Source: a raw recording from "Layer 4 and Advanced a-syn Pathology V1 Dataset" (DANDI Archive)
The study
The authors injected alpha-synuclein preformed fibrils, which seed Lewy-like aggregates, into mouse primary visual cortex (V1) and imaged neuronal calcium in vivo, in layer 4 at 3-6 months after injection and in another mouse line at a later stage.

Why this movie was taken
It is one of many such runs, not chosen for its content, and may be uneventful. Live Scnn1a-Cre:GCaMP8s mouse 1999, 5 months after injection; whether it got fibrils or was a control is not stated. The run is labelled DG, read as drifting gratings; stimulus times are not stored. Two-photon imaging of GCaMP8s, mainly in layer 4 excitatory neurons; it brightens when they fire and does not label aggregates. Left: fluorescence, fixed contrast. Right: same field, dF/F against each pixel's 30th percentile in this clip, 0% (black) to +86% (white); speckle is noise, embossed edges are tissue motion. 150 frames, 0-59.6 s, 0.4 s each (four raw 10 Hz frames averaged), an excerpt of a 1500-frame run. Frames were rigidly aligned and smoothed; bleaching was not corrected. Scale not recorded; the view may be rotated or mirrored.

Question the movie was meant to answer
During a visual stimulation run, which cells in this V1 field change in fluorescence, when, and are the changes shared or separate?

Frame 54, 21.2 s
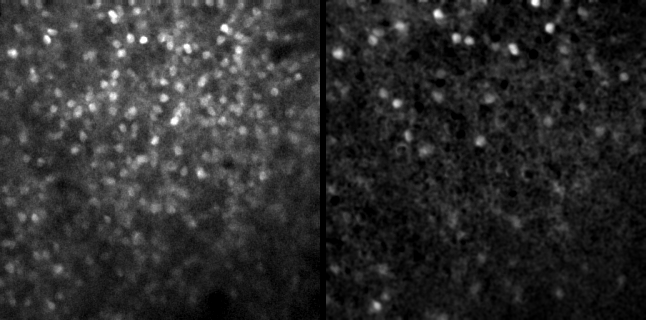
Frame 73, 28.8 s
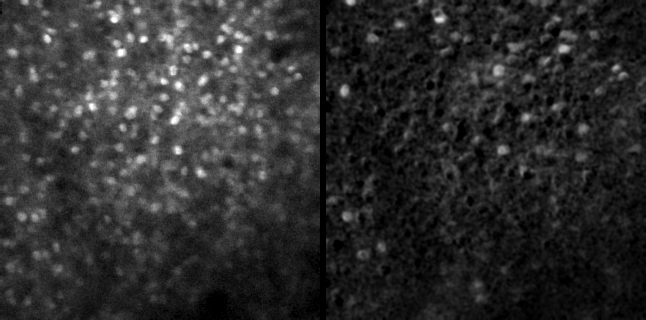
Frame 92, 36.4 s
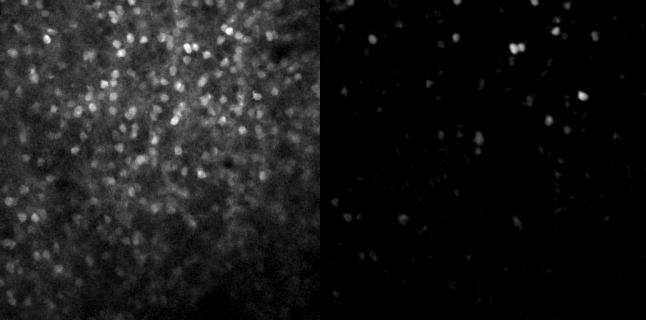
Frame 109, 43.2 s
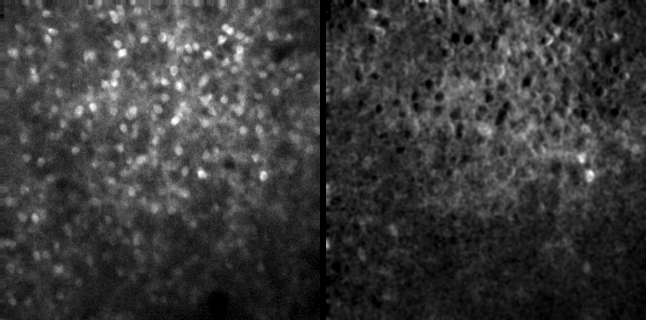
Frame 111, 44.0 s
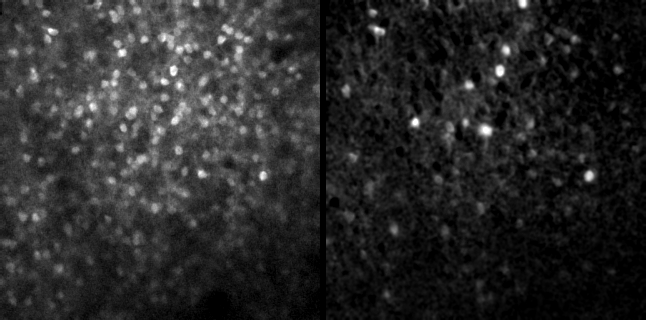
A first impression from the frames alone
A neuron is raised for about 20 s, then becomes a dark soma in the later surges. Seen: this soma is raised in almost every displayed frame from 21.2 to 42.4 s, fainter at 32.0 s, and stays visible in the near-black lulls at 36.4, 37.2 and 42.4 s. At 43.2, 52.4, 57.6 and 59.6 s the same position is a dark spot in raised mesh. It was also raised at 0.0-1.6 s. Known: GCaMP8s decays in a fraction of a second to a few seconds, so this duration needs repeated firing or lasting high calcium. Inference: a long up-state or behaviour-related drive that switches off. It also shows that a dark soma can be a healthy, recently active neuron.

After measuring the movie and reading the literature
Two linked activity bouts, not one up-state
One visual-cortex neuron is brighter than its surroundings for most of 22 seconds, but its trace is two bouts of about 11 and 8 seconds split by a near-return to rest, and it later looks like a dark spot mainly because it is quiet while the surrounding tissue brightens.

First, what is untested or came out against. The cause is untested: stimulus times, running, pupil and axial position are not available. Stimulus locking of this cell failed its test, ranking 54 of 87 active cells at the 4.0 s population rhythm. A distinct ensemble is not shown either: 9 of 86 other cells correlate above 0.6, but 6 after detrending and 3 after removing the population median (p=0.05).

The soma itself is real and lies near the top left of the field (x=47, y=38). Of 12 bright cells measured, it best fits the reader's times: bright at the start, bright through most of 21-42 s, faint at 32.0 s, visible at 42.4 s, below its surround at 43.2, 52.4, 57.6 and 59.6 s. It is the same cell throughout.

The single 20 s state does not hold. One cell, one clip: it has two bouts, 20-31 and 34-42 s, whatever neuropil fraction is subtracted. Between them it sinks to 28% of its range, close to the 20% before onset, a dip of 10 noise SD. Smaller dips near 24 and 37 s are real but partial. GCaMP8s is not expected to hold fluorescence so long without renewed firing (established; indicator paper opened), as the reader allowed. Firing is inferred.

Focus change is unlikely, not impossible. Raised cells cluster at the top of the field (8 of 24 against 3 of 63) and two neighbours run opposite at 34-42 s. But no patch shift occurs, the fall precedes the image disturbance at 43.6 s, and the touching neighbour is unchanged between 20-30 and 44-60 s.

Long runs are common: all six movies contain cells with runs of 12 s or more, 19 of 87 here after smoothing, and spectrum-matched surrogates contain more (39 of 87). Nothing ties this to fibrils.

The later dark spot is ordinary. At 43.2 s 75% of 146 somata lie below their ring. This cell is among the darkest later, but against a late baseline its soma is flat (+4, -3, 0%) while its ring is up 10-16%. A baseline from its active period and a 12% loss of mean signal deepen the contrast. Darkness here does not mean dead or unlabelled; the cell's health is not measured. Averaging four frames cannot make such bouts, but the 60 s excerpt helps make the dark spot.

The nearest paper opened, PMC6458908, already reports slow, cell-specific rate changes tied to arousal; PMC5030095 reports running effects in layer 4 V1. What is left is one more example, cause unknown. The record reports no trace.

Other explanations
1. One continuous modulated up-state that switches off. For: partial dips stay above half range, shut-off by 42.8 s, and the 32.8 s trough is slightly above the level before onset (28% against 20%). Against: that 10 SD near-return, robust to neuropil coefficient; little bimodality (Gaussian mixture BIC -5 for one, -11 for two components, a check: two slightly preferred). About 10%.
2. Focus change or tilt. For: raised cells cluster at the top of the field (8/24 active cells with y<60 against 3/63 elsewhere); image correlation dips (0.963 at 19.5-30 s, 0.931 at 43.6 s); two neighbours run opposite at 34-42 s (r=-0.25 and -0.45), as focus shift could do. Against: no patch shift; the fall is complete at 42.8 s, before the 43.6 s dip; the touching neighbour is the same at 20-30 and 44-60 s (243 and 243) while this cell is 452 and 256; flat neuropil. Axial position was not measured. About 4%.
3. Neuropil bleed-through: result unchanged for coefficients 0 to 1; r=0.44 with neuropil. Under 1%.
4. Bleaching or drift: mean falls 153 to 135 units. It contributes to the late dark spot and to 7% against 20% resting levels, but not to reversible rises.
5. Fibril effect: untestable, injection status unknown; similar runs in all movies. Under 1% as a needed cause.

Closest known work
Nearest opened: PMC6458908 (passages). Single neurons in mouse frontal cortex change firing over tens of seconds, largely with arousal; it cites V1 neurons coupled positively and negatively to arousal. Same: timescale and cell-specific slow modulation. Differs: electrophysiology, frontal cortex, hours of data, arousal measured. Left as new: only one more example, in layer 4 during a grating run, with cause unknown.
PMC5030095 (opened, passages): two-photon in V1 layers 2/3 and 4; running raises excitatory responses during gratings, layer 4 similar. Differs: running measured, GCaMP6f, no fibril study.
PMC10060165 (opened, passages): jGCaMP8s has fast rise and slow decay; in fly visual stimulation half-decay is about 0.2 s. I did not read the mouse half-decay value.
PMC8643497 (opened, passages): fibril-seeded mice, S1 layer 2/3 hyper-reactivity, unchanged transient kinetics. Differs in area, layer, seeding site, indicator.
PMC8376248, PMC11015011 (abstracts only): visual cortex ensembles. PMC4534383 (abstract only): shared gain.

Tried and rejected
Against my own draft: stimulus locking (rank 54 of 87 at 4.0 s, best period 5.6 s; inside 20-43 s, 12-13 s fits best at 38% but spans too few cycles); a distinct coactive ensemble (falls from 9 to 3 of 86 cells; 29 other cells have at least as many partners); 'three or four separate rises' (threshold-dependent); long runs beyond chance (surrogates give more).
Also done: patch registration (failed on a library argument in a check, rerun); neighbour control; Gaussian mixtures, where several other cells fit two or three components better, not pursued; tracking the cell in the overlapping movie, no match.
Cannot be run: link to stimulus, running or pupil (not stored), axial drift, spike inference on the full 1500 frames.
Processing: averaging four raw frames blurs events under 0.4 s and cannot create 8-11 s bouts; rigid alignment cannot correct focus; the excerpt starts at raw frame 288, so the first raised period is cut, and the 60 s clip sets the percentile baseline behind the dark spot.

